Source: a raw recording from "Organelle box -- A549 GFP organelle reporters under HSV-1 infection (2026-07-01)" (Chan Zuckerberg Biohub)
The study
Live A549 human lung adenocarcinoma cells, each well carrying one GFP-tagged organelle marker, are left uninfected or infected with mCherry-tagged herpes simplex virus 1 (HSV-1) at MOI 3 and imaged on a spinning-disk confocal. For this marker there are 9 uninfected fields (well A4) and 16 infected fields (well B4); fields of one well may overlap and are not independent replicates.

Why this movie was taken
It is one uninfected control field, a comparison for the infected well. Top left: GFP-tagged ACTB (actin cytoskeleton), a maximum projection that may not span the whole cell depth. Top right: label-free phase, reconstructed from brightfield, one plane. Bottom left: virus mCherry channel, one plane. Bottom right: Hoechst (DNA), one plane. There are only 7 frames, at 0, 3, 6, 9, 12, 15 and 18 h after virus was added to the infected wells; no virus was added here. Scale is 0.351 µm per pixel. Fluorescence is reduced in size and shown at fixed contrast with gamma 0.7; the brightest parts can saturate. Bleaching, drift and focus are not corrected, and cells can move, divide or detach unseen between frames.

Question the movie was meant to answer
Without virus, how do the actin marker, cell shape, nuclei and cell coverage look over 18 h, and what, if anything, changes?

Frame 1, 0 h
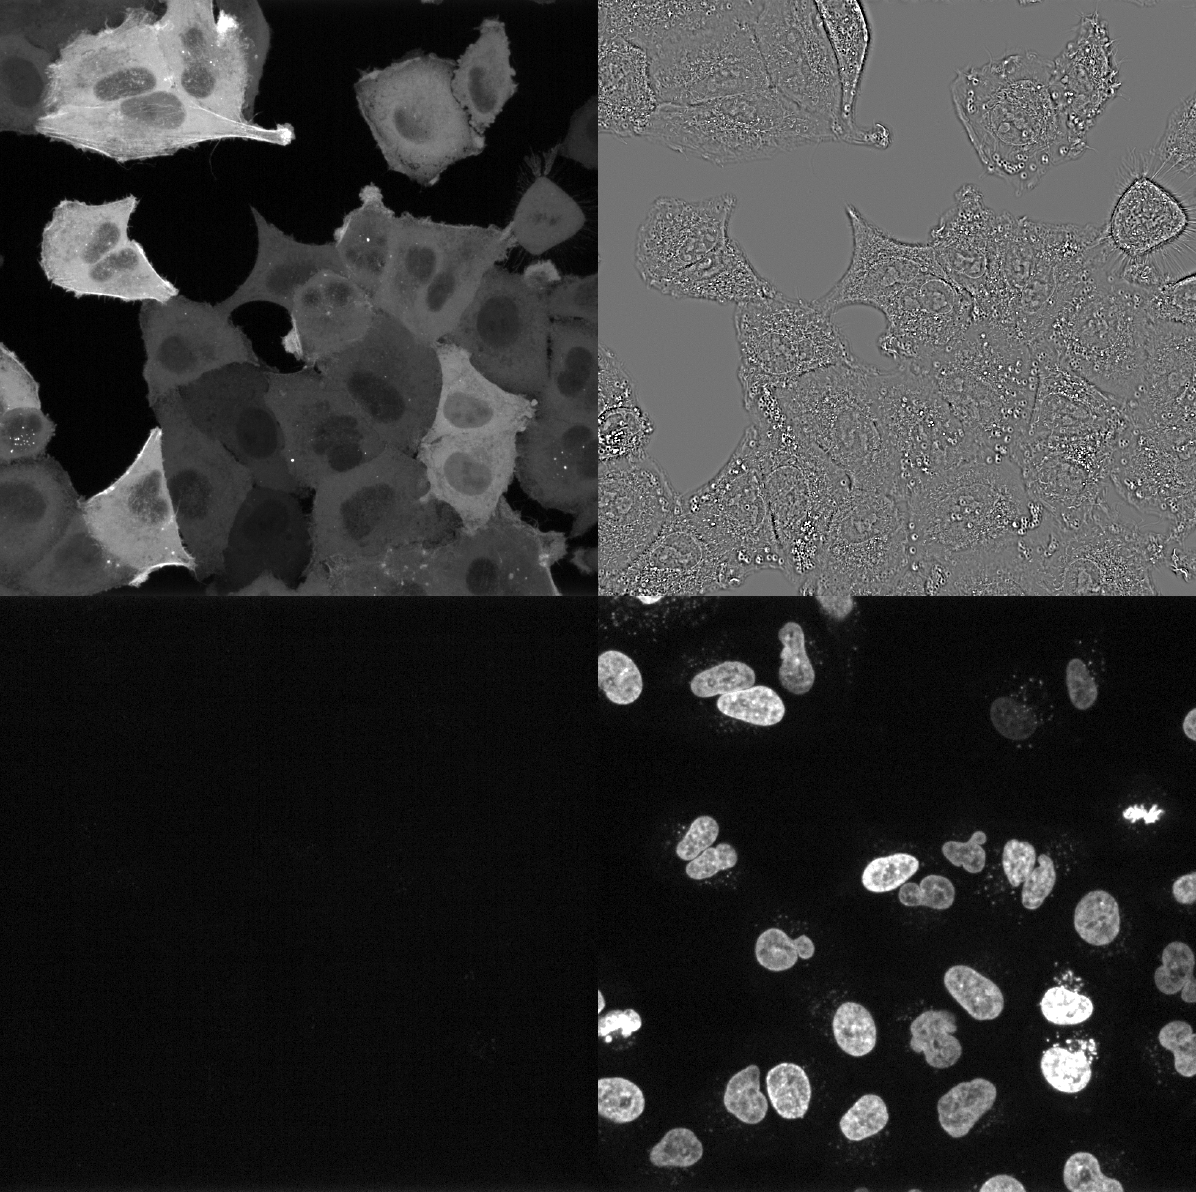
A549 cells are epithelial tumour cells that spread into a sheet, and actin sets their shape. Monomers assemble into branched networks that push the free edges outward, and into contractile bundles that pull cells taut and hold neighbours together. GFP-ACTB reports both filaments and the unassembled pool, so the diffuse cytoplasmic glow is not all filament. This uninfected field asks how much these cells change by themselves over 18 h, so that HSV-1 effects can be judged against it.

The population looks attached and proliferating. Most cells form a sub-confluent sheet with open gaps, covering roughly 70-80% of the substrate. Cells at its margins carry actin-rich ruffles and short protrusions, while concave edges bear smooth, bright actin rims, probably bundles under tension. GFP level differs severalfold between neighbours, most likely from uneven expression. Over a typical nucleus the marker falls to about 0.6 of the surrounding level, and actin above and below the nucleus may contribute to that. This fits a low nuclear pool; in other cells exportin-6 carries actin out of the nucleus (PMC6694222).

One cell at the right is in mitosis: it has rounded up, stays anchored by radiating retraction fibres, and its chromosomes are condensed into a compact plate, consistent with metaphase. Several interphase nuclei are lobed or budded, and some lie in close pairs, perhaps in binucleate cells; such irregularity therefore exists without virus. Cytoplasmic Hoechst puncta are probably dye in endolysosomes. The mCherry channel is dark apart from faint puncta, clearest over two granular, Hoechst-rich cells. With no virus here, these are probably autofluorescence or dye bleed-through.

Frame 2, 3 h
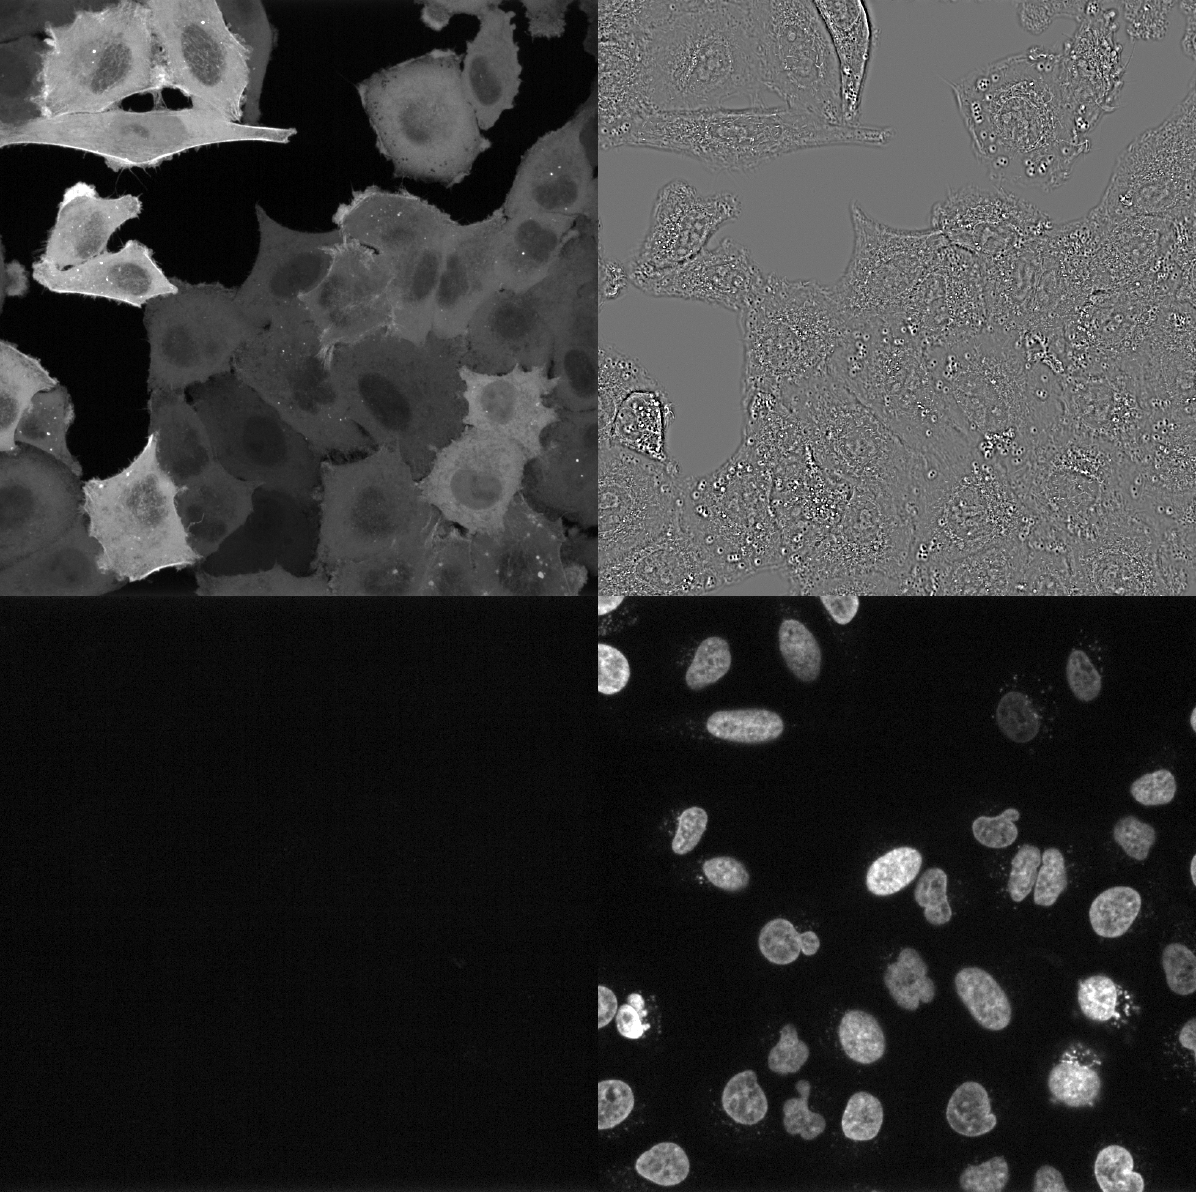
Over these three hours the cells divide, move and close part of the open space, all without virus. The metaphase cell has evidently finished mitosis: two flattened cells with similar-sized nuclei now occupy its place and adjoin the sheet. Below, one nucleus with a bright Hoechst rim has probably given way to two smaller, lobed ones, suggesting another division between frames.

The small hole inside the sheet has closed, most likely because bordering cells pushed actin-driven protrusions into it. At upper left the opposite happens: a gap opens between bright cells and the lower one stretches into a spindle along its actin-rich edge, its nucleus elongating too, as expected if tension reaches the nucleus.

The bright left-hand pair has separated into two cells, so it is no longer a binucleate candidate; another close nuclear pair stays together. Some budded nuclei persist. Several nuclei look dimmer in Hoechst, which bleaching or focus could explain. The mCherry channel still holds only faint puncta over the granular cells and does not brighten, as expected without virus.

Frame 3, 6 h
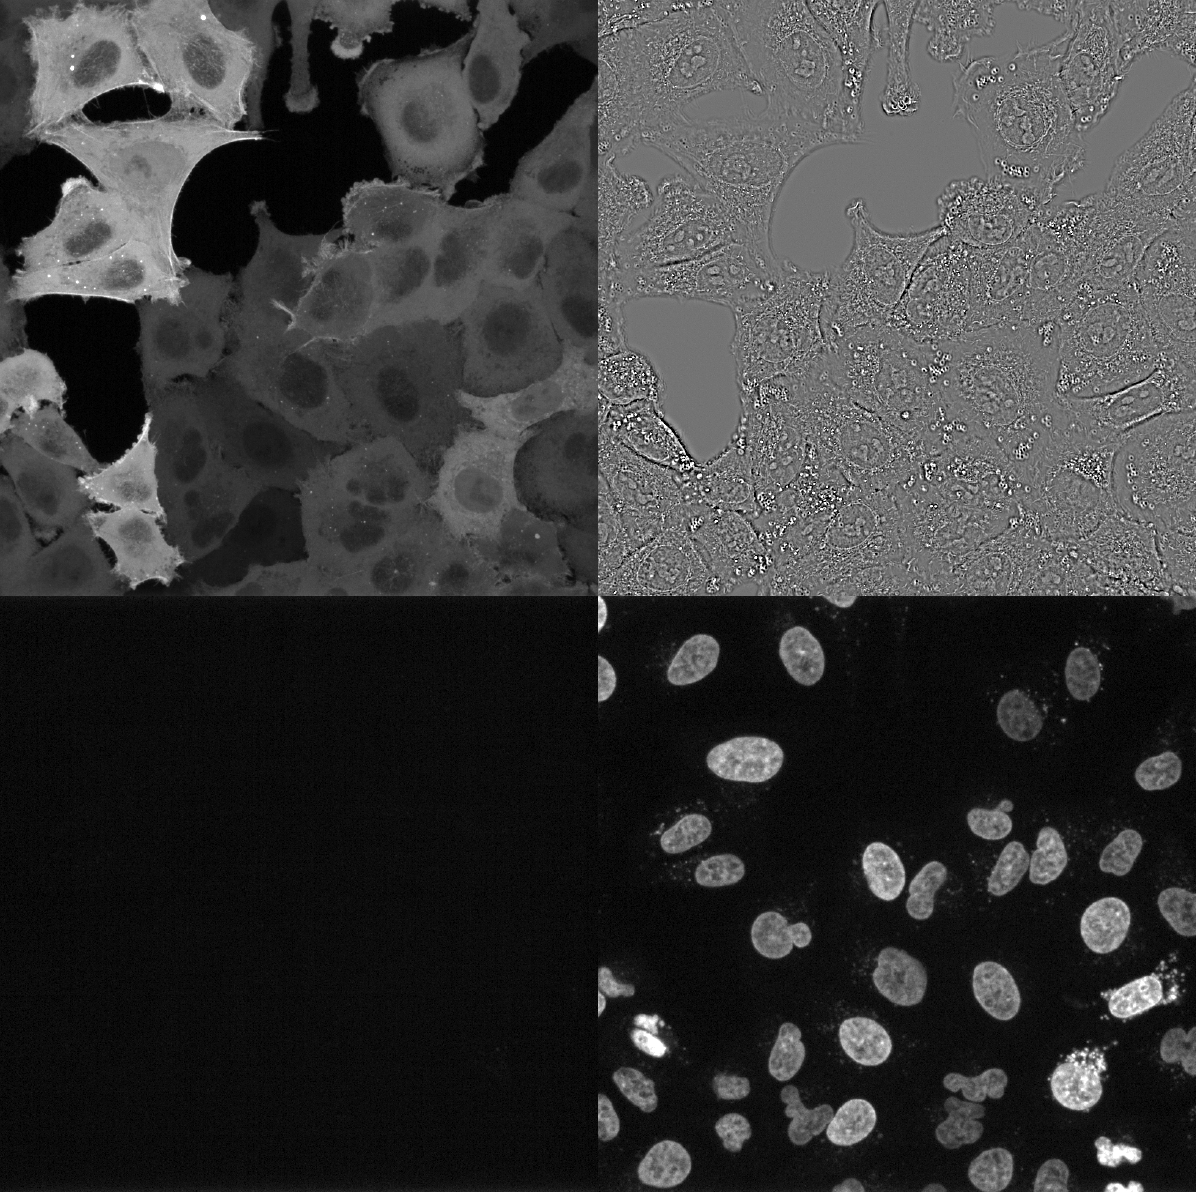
The uninfected cells keep dividing and spreading, and they divide the open space into smaller gaps. The upper-left spindle cell has fanned out, and broad actin-rich contacts now join it to the pair below. Its concave, bright-rimmed free edges suggest contractile bundles strung between adhesions. Its nucleus has widened, which fits the earlier idea that cell stretching shapes it. The isolated upper-right pair of cells now appears to touch the sheet.

At the lower left, one strongly GFP-positive cell has become two, each with a smaller nucleus, so a division probably occurred between frames. In the lower centre, one nucleus has given way to two multilobed ones that seem to share a cell outline. This suggests uneven nuclear reassembly after mitosis, with cytokinesis incomplete or failed. In the lower-right corner, two condensed, irregular chromatin masses lie side by side where one indented nucleus stood, most likely another mitosis near its end. Meanwhile, a central lobed nucleus has become smoother, so some lobing may be reversible, while the budded nuclei persist.

The close nuclear pair has moved from about 9 to 14 µm apart, but GFP-ACTB shows no clear border between the two, so a binucleate cell remains possible. The compact, Hoechst-bright nucleus at the left edge could mark a stressed cell, but this is unproven. The mCherry channel holds only the same faint puncta.

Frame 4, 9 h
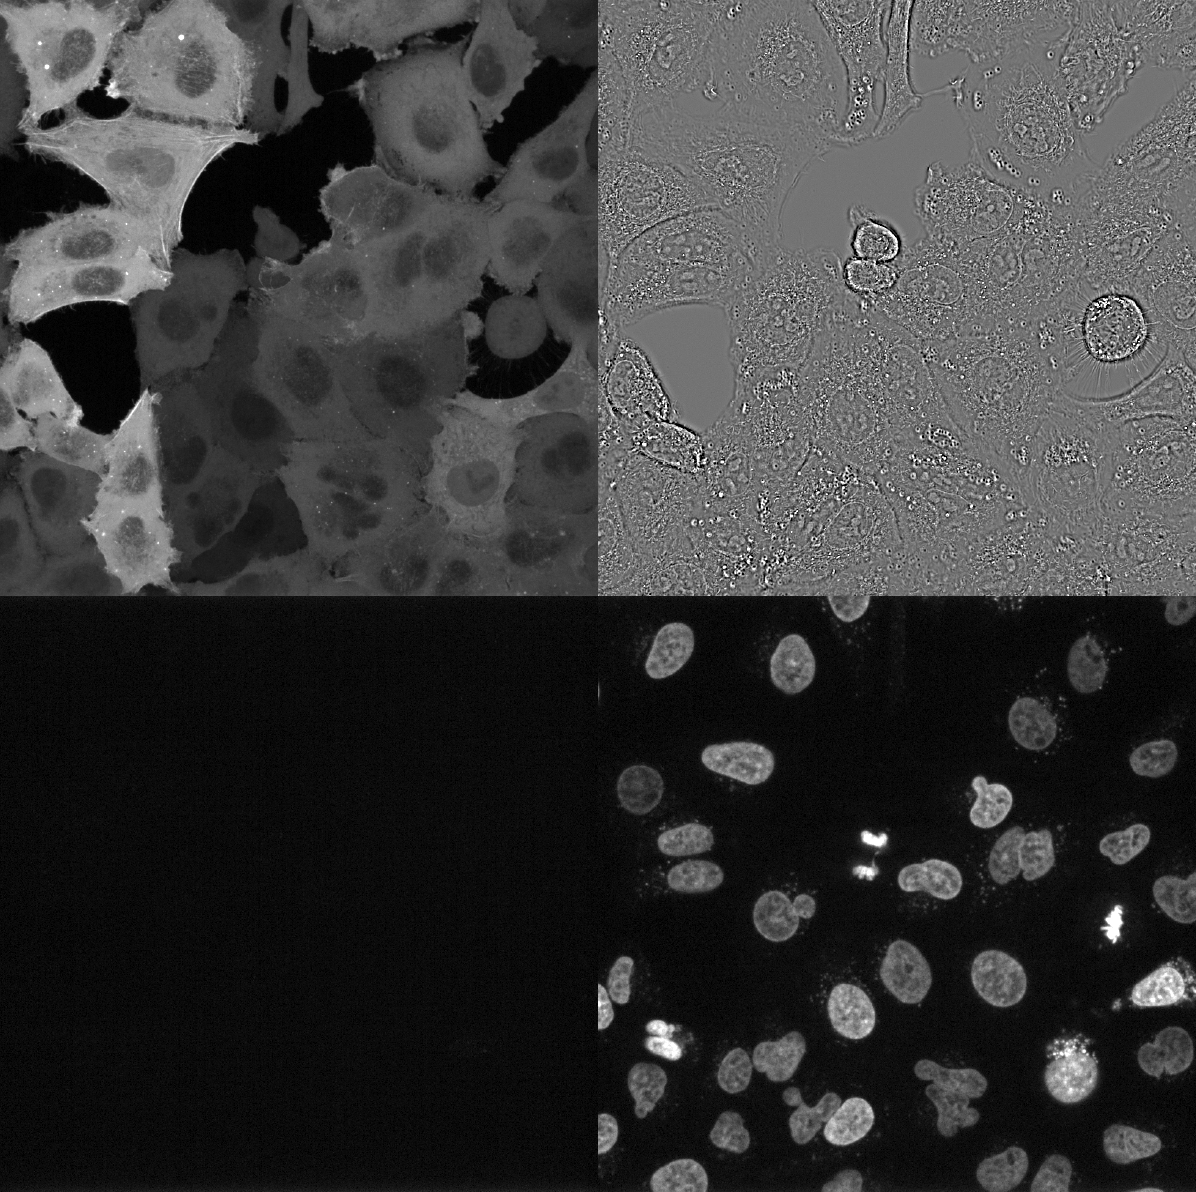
The uninfected cells are still cycling, and two are caught in mitosis. In the centre, one cell is finishing: a furrow separates two rounded daughters, each holding a condensed chromosome mass. A thin Hoechst thread joins the masses, probably a chromatin bridge, the sort of missegregation that could contribute to the budded nuclei seen here. At the right, a flat cell with a large round nucleus has rounded up. Its plate-like chromosomes suggest metaphase, and GFP-ACTB now fills its interior, consistent with nuclear envelope breakdown. Its retreat has bared a ring of substrate crossed by retraction fibres, so coverage can fall locally without cell death. Over the whole field it still rises, from about 83 to 87% in GFP and 90 to 94% in phase, because spreading and arriving cells more than compensate.

The condensed chromatin of the lower-right corner has dimmed and spread into a flat nucleus, as expected when a daughter reassembles its nucleus after mitosis. The two multilobed lower-central nuclei now abut, strengthening the failed-cytokinesis reading.

At the left edge, a cell with almost no GFP has occupied a gap, so coverage must be judged from phase. The mCherry channel holds only its faint puncta over granular cytoplasm.

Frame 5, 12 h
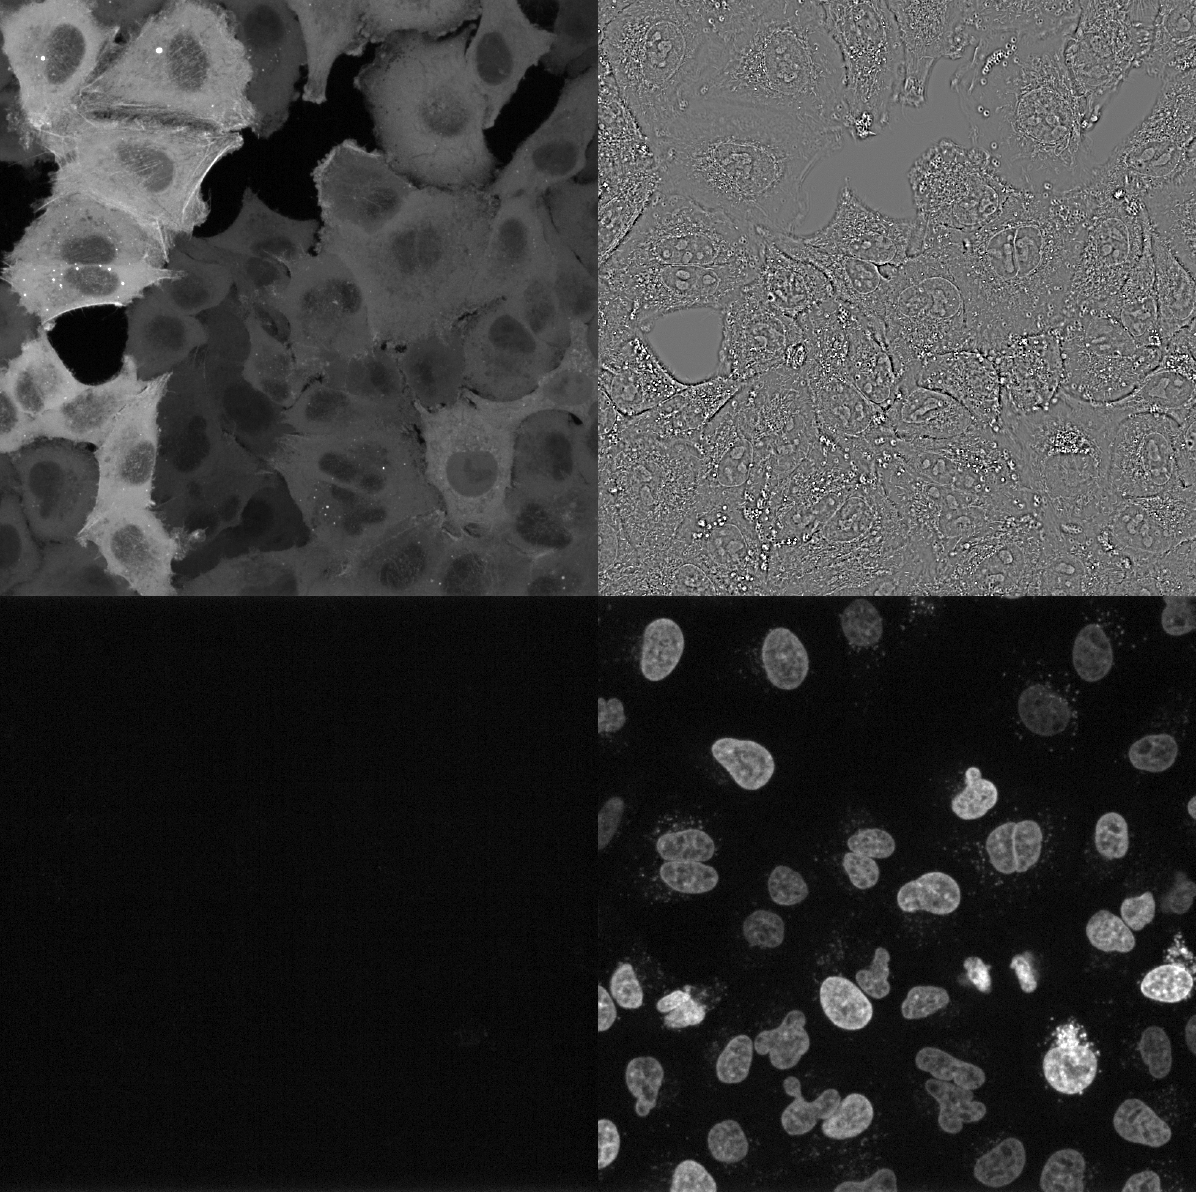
Mitotic exit and respreading dominate this interval, and they push the uninfected sheet toward confluence, with coverage reaching about 93% in GFP and 97% in phase. The right-hand metaphase cell has given two flattened daughters that cover its bare ring, so that loss of coverage was temporary. The furrowing central pair has spread too, sending a pointed protrusion into the open space. Its nuclei look smooth and the chromatin thread is no longer visible, so any bridge left no obvious bud in this plane.

Below, two large nuclei have probably each divided: one gave two compact, still-reassembling nuclei, the other a smooth and a lobed one. The budded nucleus beside the central gap is replaced by two small nuclei, so budding probably did not block division.

The close pair right of centre is now pressed flat together within continuous GFP-ACTB cytoplasm, which again favours a binucleate cell. One granular cell keeps a faint mCherry smudge over its granules and Hoechst puncta. The smudge has been there since 0 h and is only slightly stronger now, so it is probably endolysosomal autofluorescence or dye bleed-through, not virus.

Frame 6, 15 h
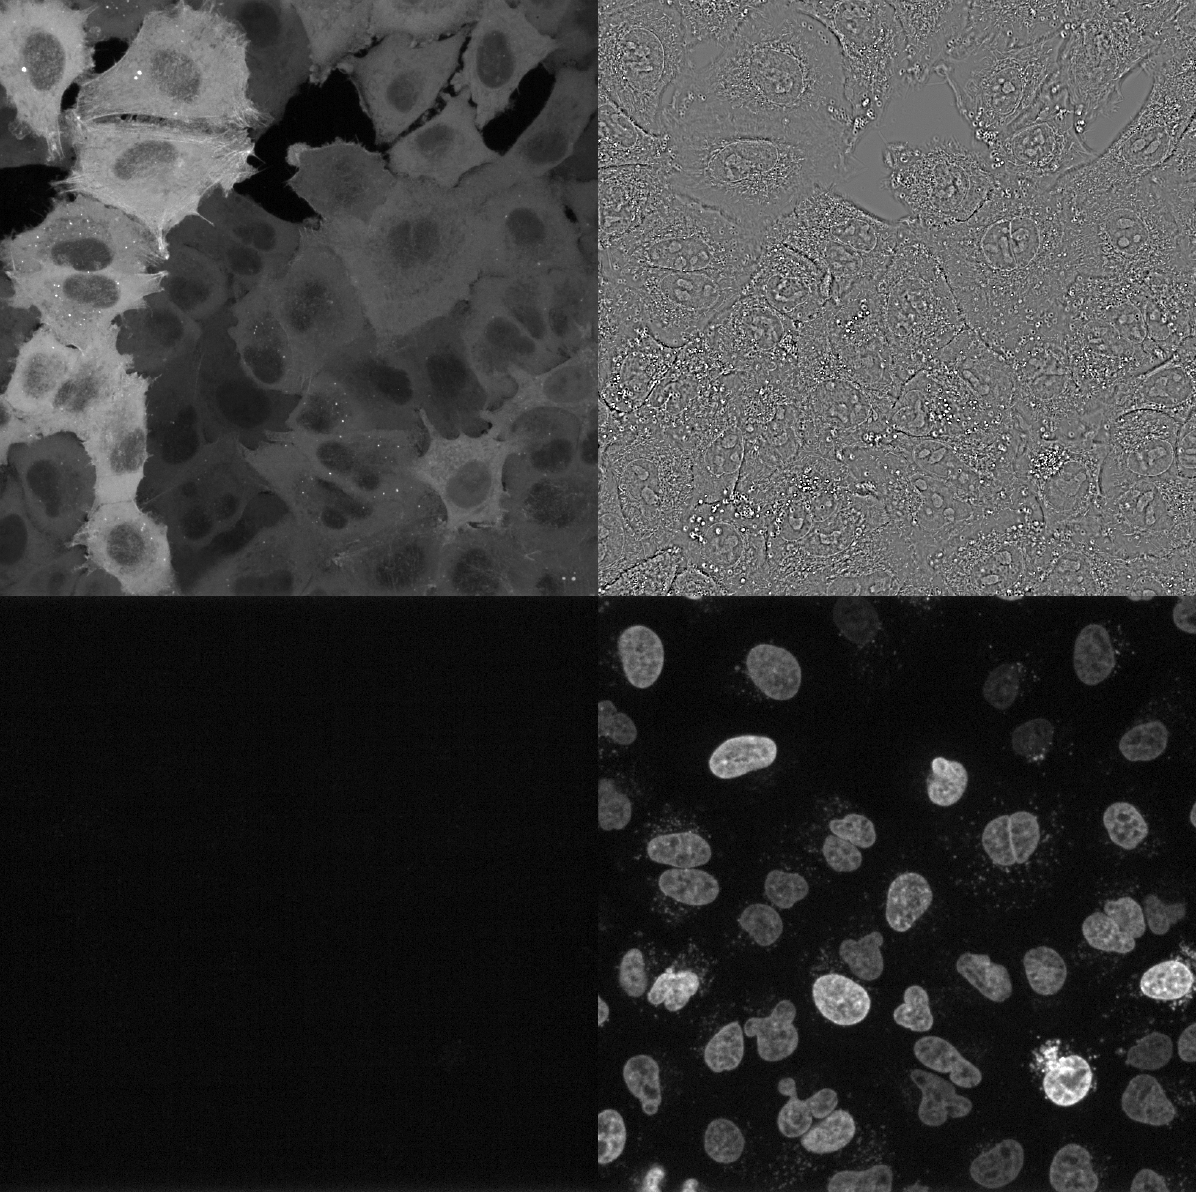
The uninfected cells go on dividing and close more of the sheet, including the lower-left hole, now filled in both GFP-ACTB and phase. The bright actin rim above it has gone; contraction along that rim and crawling by the cells below could both have contributed. The upper central gap has also narrowed.

At upper right, one broad cell with a dim nucleus has become two cells with smaller nuclei and an actin-rich border, so it probably divided. The two compact nuclei at lower centre have enlarged and dimmed in Hoechst, supporting post-mitotic reassembly over death. At the bottom edge, two condensed chromatin masses in adjoining cells cut off by the field edge suggest another late mitosis.

The lobed central nucleus is now a smooth oval, further evidence that lobing can reverse, whereas the flattened pair stays together, consistent with a binucleate cell. The granular, puncta-rich cell has contracted by roughly a quarter of its area, perhaps under stress, but its mCherry smudge has not grown, which argues against viral expression.

